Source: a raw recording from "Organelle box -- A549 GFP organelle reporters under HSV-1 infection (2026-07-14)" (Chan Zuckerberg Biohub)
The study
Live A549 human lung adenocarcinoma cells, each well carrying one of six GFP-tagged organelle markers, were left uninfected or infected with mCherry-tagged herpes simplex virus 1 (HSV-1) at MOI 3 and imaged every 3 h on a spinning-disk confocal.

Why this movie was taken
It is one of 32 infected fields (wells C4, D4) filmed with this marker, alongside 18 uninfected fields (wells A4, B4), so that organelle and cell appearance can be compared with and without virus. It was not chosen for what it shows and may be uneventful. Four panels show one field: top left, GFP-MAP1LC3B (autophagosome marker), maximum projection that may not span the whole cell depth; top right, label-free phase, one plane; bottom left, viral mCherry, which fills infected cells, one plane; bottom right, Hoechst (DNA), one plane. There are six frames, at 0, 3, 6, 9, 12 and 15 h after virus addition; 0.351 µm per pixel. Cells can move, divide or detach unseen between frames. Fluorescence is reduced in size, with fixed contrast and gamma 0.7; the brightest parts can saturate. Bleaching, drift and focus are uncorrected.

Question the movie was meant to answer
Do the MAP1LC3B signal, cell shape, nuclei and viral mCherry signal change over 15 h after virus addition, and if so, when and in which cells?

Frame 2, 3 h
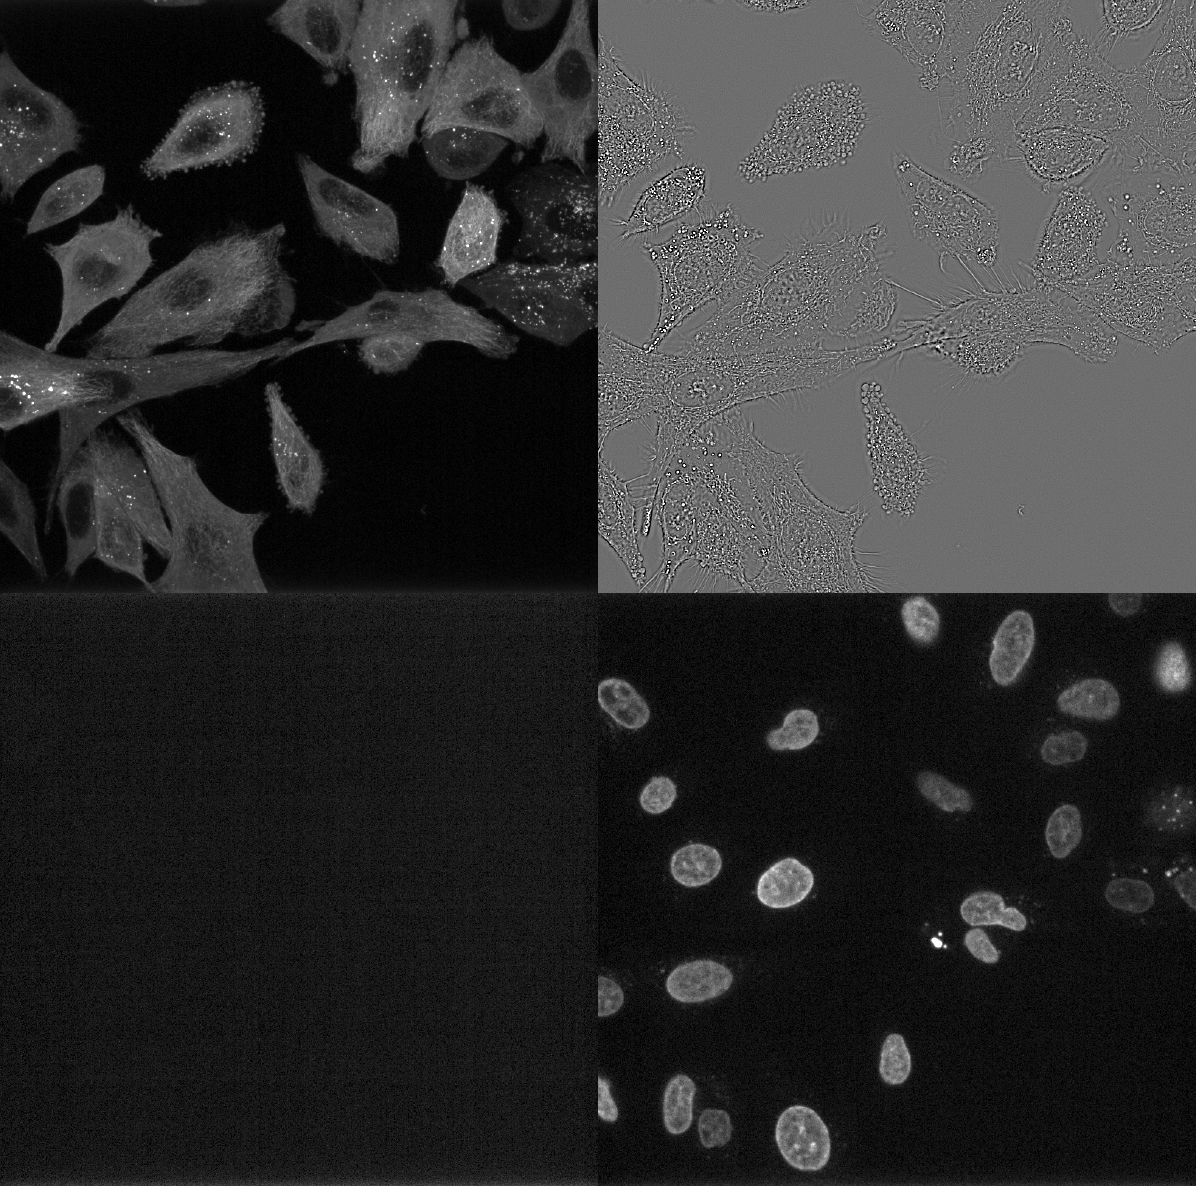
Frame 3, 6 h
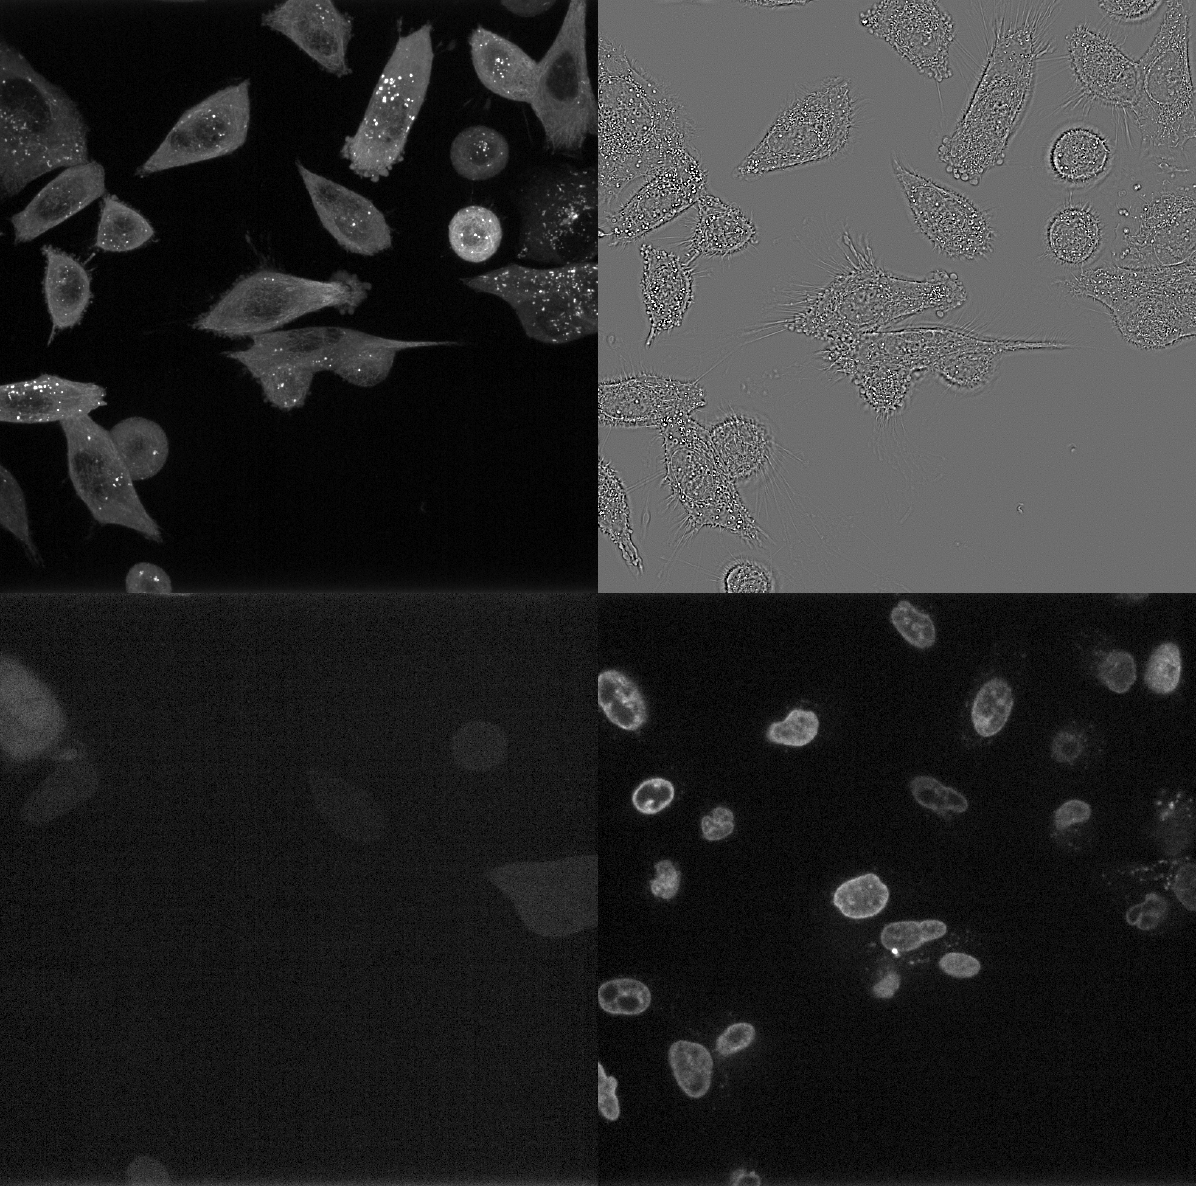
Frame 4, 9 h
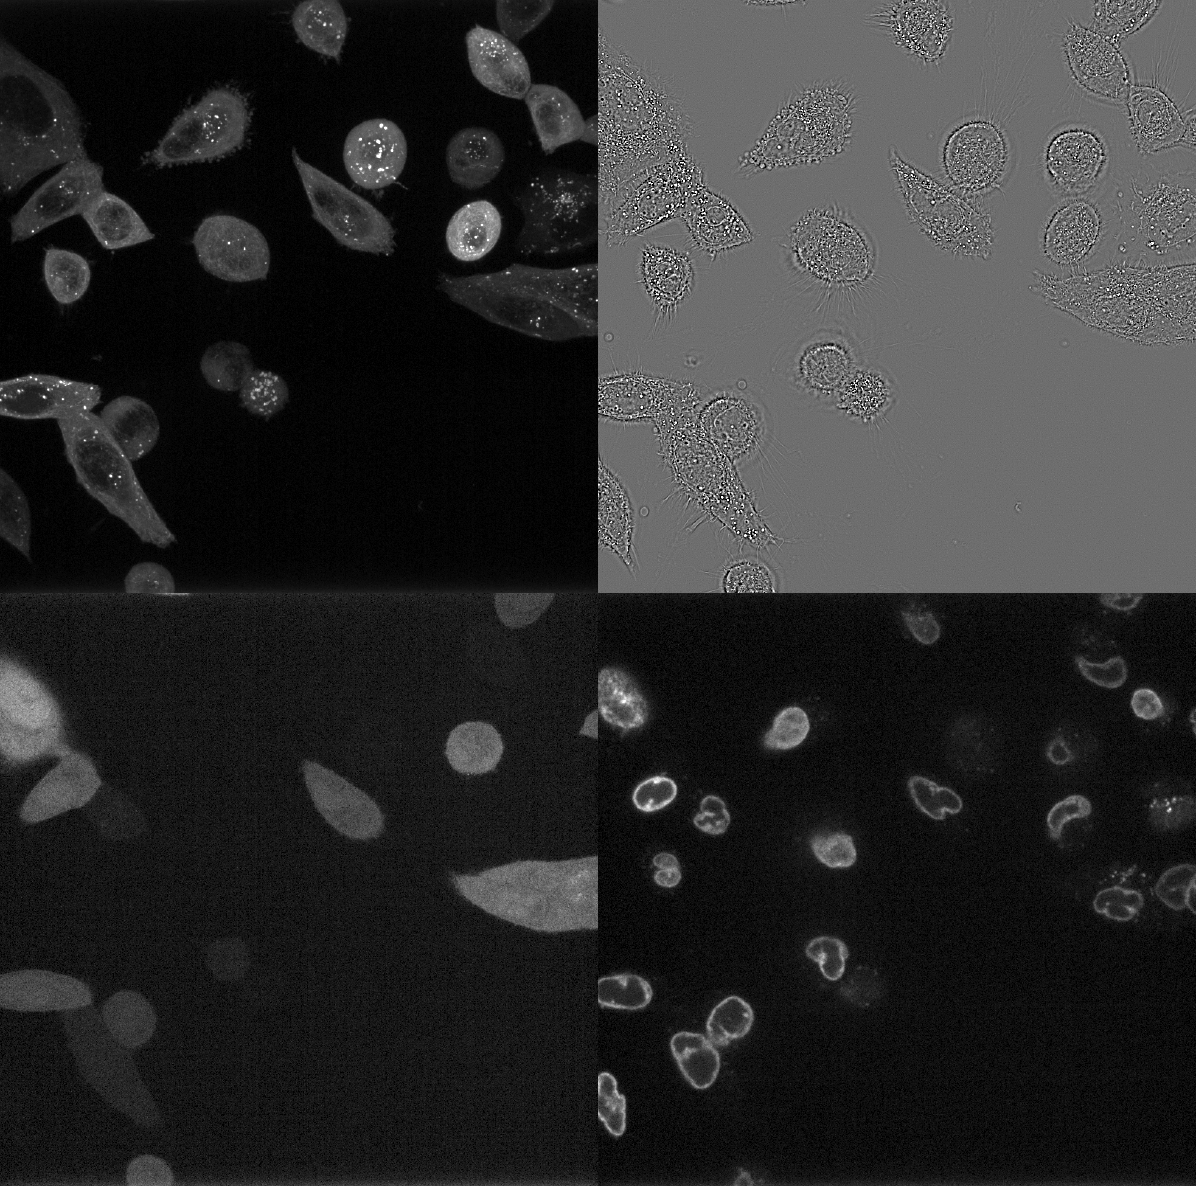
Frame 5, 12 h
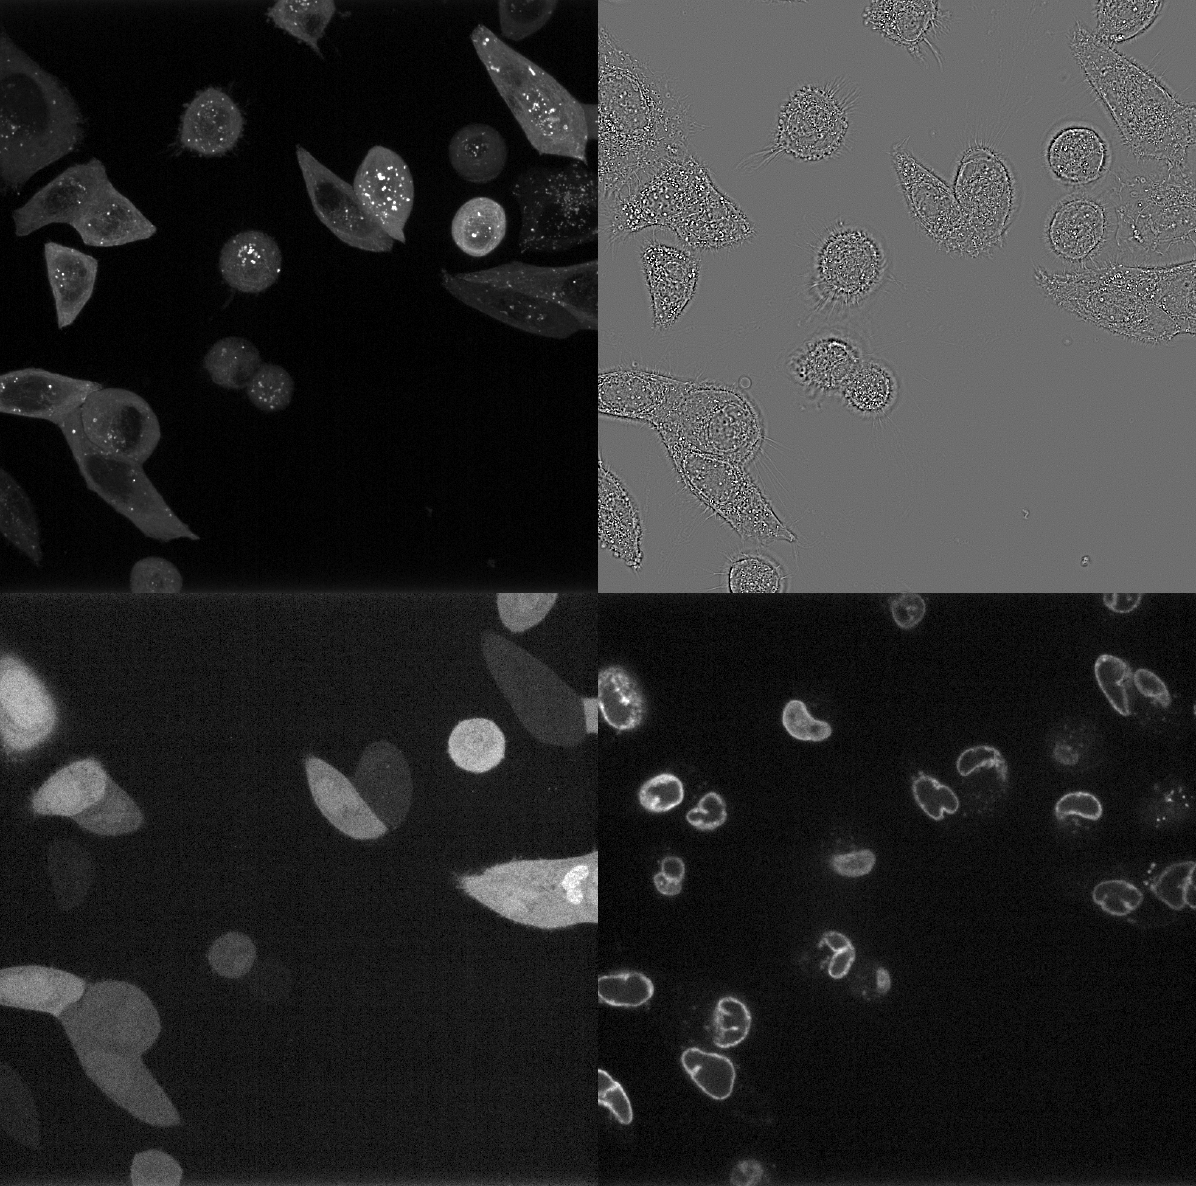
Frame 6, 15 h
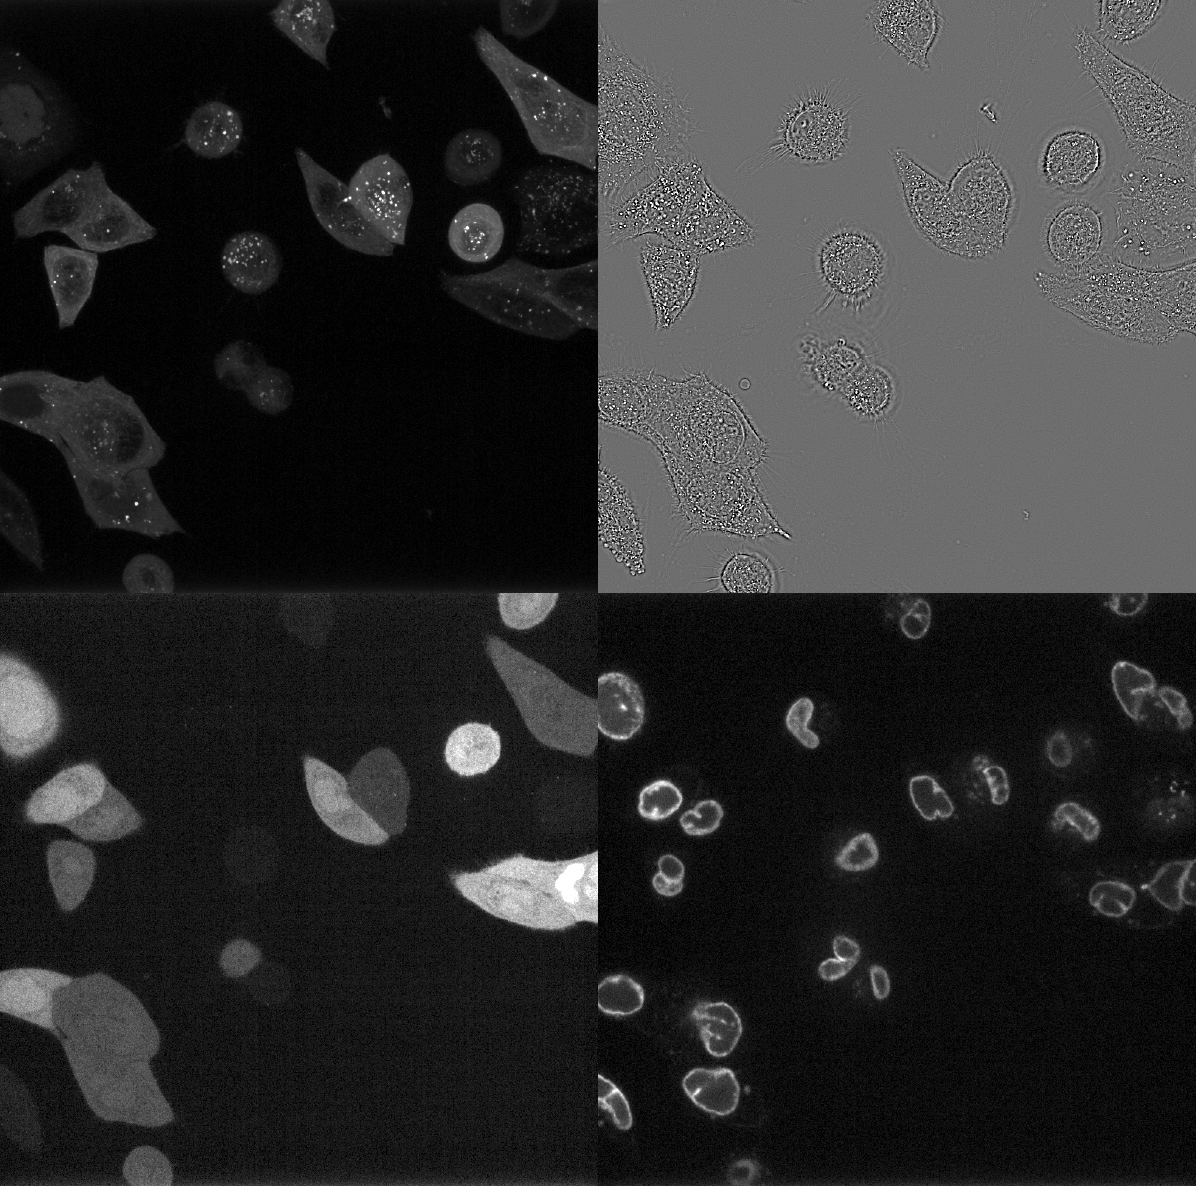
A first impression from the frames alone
Large MAP1LC3B puncta appear one or two frames before mCherry in individual cells. Seen: the tall cell has large puncta at 6 and 9 h while mCherry-negative, then is weakly positive at 12 h and brighter at 15 h as its puncta dim. The central sphere lacks prominent puncta at 9 h, gains large ones at 12 h while negative, and shows faint mCherry at 15 h. Inference: the lack of field-wide correlation between puncta and mCherry may hide an ordered sequence within each cell: puncta accumulate before detectable late expression, then thin as viral expression rises. A DNA-sensing or stress response later restrained by viral proteins could produce this order. The beaded cell, rounded and punctate but negative at 15 h, would be predicted to turn positive next. Very few cells support the order, and rounding itself concentrates puncta in a projection.

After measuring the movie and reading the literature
Autophagy-marker dots thin after viral signal appears
In 58 herpes-infected lung cells followed in four fields, bright dots of an autophagy marker were usually strongest around the time the virus's red signal became detectable and sparser afterwards (brightness fell in 38 of 52 cells), but only 9 of 43 cells had strong dots beforehand.

The test most needed came out against the headline: puncta do not generally precede mCherry. Of 43 cells with pre-onset frames from 6 h, 9 show strong LC3B puncta before onset, and in 6 of those mCherry may already be creeping up, leaving 5 of 43. Two needed tests were not run: uninfected cells that round up to the same shape, and flux.

The two named cells are real examples. The central sphere gains puncta at 12 h with mCherry at background and turns weakly positive at 15 h. The tall cell has large puncta at 6 h without mCherry, but is marginal at 9 h and has most punctum signal at 12 h, when clearly positive. It may have carried bright puncta at 0 h.

What the four infected fields show is puncta strongest around onset and sparser afterwards. Signal falls from onset to the next frame in 38 of 52 cells, or 35 of 52 divided by cell GFP. Strong puncta occur in 22% of 58 onset frames and in 0 of 49 frames two or more later. Permuting onset times within frame-centred data gives p<=0.0002 for onset versus later, and the main movie is not needed for it. Against this, one field falls in only 6 of 12 cells, relative area falls in only 32 of 52, and the GFP-divided fall at two frames is 23 of 37, neither significant.

The rise into onset is less secure: 29 of 43 cells, or 35 of 43 divided by GFP, but absent from the main movie (7 of 15) and from the regression adjusted for shape, time and GFP. Two of four cells that never turned positive also burst.

Could the imaging produce it? GFP is a maximum projection, so rounding can pile up puncta; yet shape has no positive effect, and round cells after onset are punctum-poor. Loss of reporter is the stronger rival: cell GFP falls in 50 of 52 cells after onset and may account for much of the decline. The single-plane mCherry can be detected late, and 3-h sampling cannot resolve a shorter lead. Two uninfected fields have fewer strong-puncta regions (5 of 238 against 27 of 322), but are denser.

Cause is untested. DNA sensing followed by viral restraint is a published model (PMC9655901), not something seen here.

No paper comes with the data. Early-up, later-few GFP-LC3 puncta with red HSV-1 are reported in fixed mouse L cells (PMC3416809). What remains is alignment to each cell's own onset, not found in my limited search. Tracks were hand-placed and unblinded, and fields within a well are not independent.

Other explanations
1. Loss of reporter: shutoff, bleaching or dilution lowers GFP-LC3, so puncta fade without less autophagy. For: cell GFP falls from onset to next frame in 50/52 cells; area test 32/52 (p=0.13); GFP-divided two-frame test 23/37 (p=0.19). Against: GFP-divided fall 35/52 (p=0.018), permutation p=0.0002, adjusted regression. About 45% that it is the larger part of the decline. Bleaching was not calibrated against tracked uninfected cells.
2. Maximum projection plus rounding piles up puncta. For: cells retract and round from 3 to 9 h, and the projection may miss depth; it can change single-cell values. Against: circularity coefficient -0.38 [-1.19, 0.48]; round cells after onset have low puncta (medians 4.7 and 4.1 against 10.1 at onset); some unrounded cells burst. About 10% as main cause. Shape-matched uninfected cells were NOT measured.
3. GFP expression level: bright cells exceed an absolute cut more easily (log GFP coefficient 0.87). For: tall cell and main E are bright. Relative measures keep onset alignment. Explains which cells look striking; about 15% for timing.
4. Late mCherry detection (single plane, threshold, maturation): 6 of 9 'early' bursts already have mCherry of 4.7-7.8. About 60% that it explains most apparent lead. Does not cover the tall cell at 6 h (mCherry 0.1).
5. General stress: infected fields are sparser; about 15%; 2 of 4 never-positive cells burst, for it; onset alignment, against it.
6. Tracking or selection error: 3-h gaps, hand-placed, unblinded points; disk ROIs can include neighbours.

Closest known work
Nearest: PMC3416809 (passages opened). L cells with stable GFP-LC3 and HSV-1 mRFP-VP26, MOI 10, fixed at 6, 10 and 24 h: puncta rise early and infected cells have few at 10 h. Same early-up, later-few sequence with a red virus; differs in fixed mouse cells, not aligned to each cell's viral onset. Left as new: only that per-cell alignment, in live A549 cells.
PMC9655901 (opened): review of early autophagy stimulation then restraint by ICP34.5 and Us11, cell-type dependent; the first reader's model. Cites McFarlane 2011, Rasmussen 2011, Ahmad 2019 (originals not opened, and may narrow the novelty further).
PMC11311385 (opened in part): infected H4 and HaCaT cells lose autophagy receptors and LC3 (LC3-I from 8 hpi in H4); bulk blots. Compatible with the decline and with rival 1.
PMC12294389 (opened in part): GFP-LC3B cytoplasmic puncta in infected HOG cells at 6 hpi, with cautions on LC3 artefacts.
PMC6401484 (abstract only): LC3 clusters in antigen-negative neurons near infected ones.
PMC9417302 (abstract only): STING-induced LC3 lipidation; mechanism lead only.

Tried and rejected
Automatic GFP segmentation merged touching cells, so hand-placed points with a fixed disk ROI were used, with segmentation only for shape covariates (173 cell-frames, 53 cells). Nuclei-centred sampling gave the uninfected comparison. A first peak-offset tally mixed in 0-3 h values; tests were repeated with 6-15 h only. mCherry cut-off varied over 4-30: the raw peak stayed at onset, but the GFP-divided peak split between onset and +1 at the lowest cut-off. Saturated GFP pixels are few (at most 583 of about 355,000 in infected fields), and consecutive frames all differ. Claims dropped on re-checking: that puncta rise before onset as a rule, and that the sign tests are matched for clock time (only the permutation and regression are). Not done: blinded tracking, shape-matched uninfected cells, track-level bleaching in controls, the other 28 infected fields.

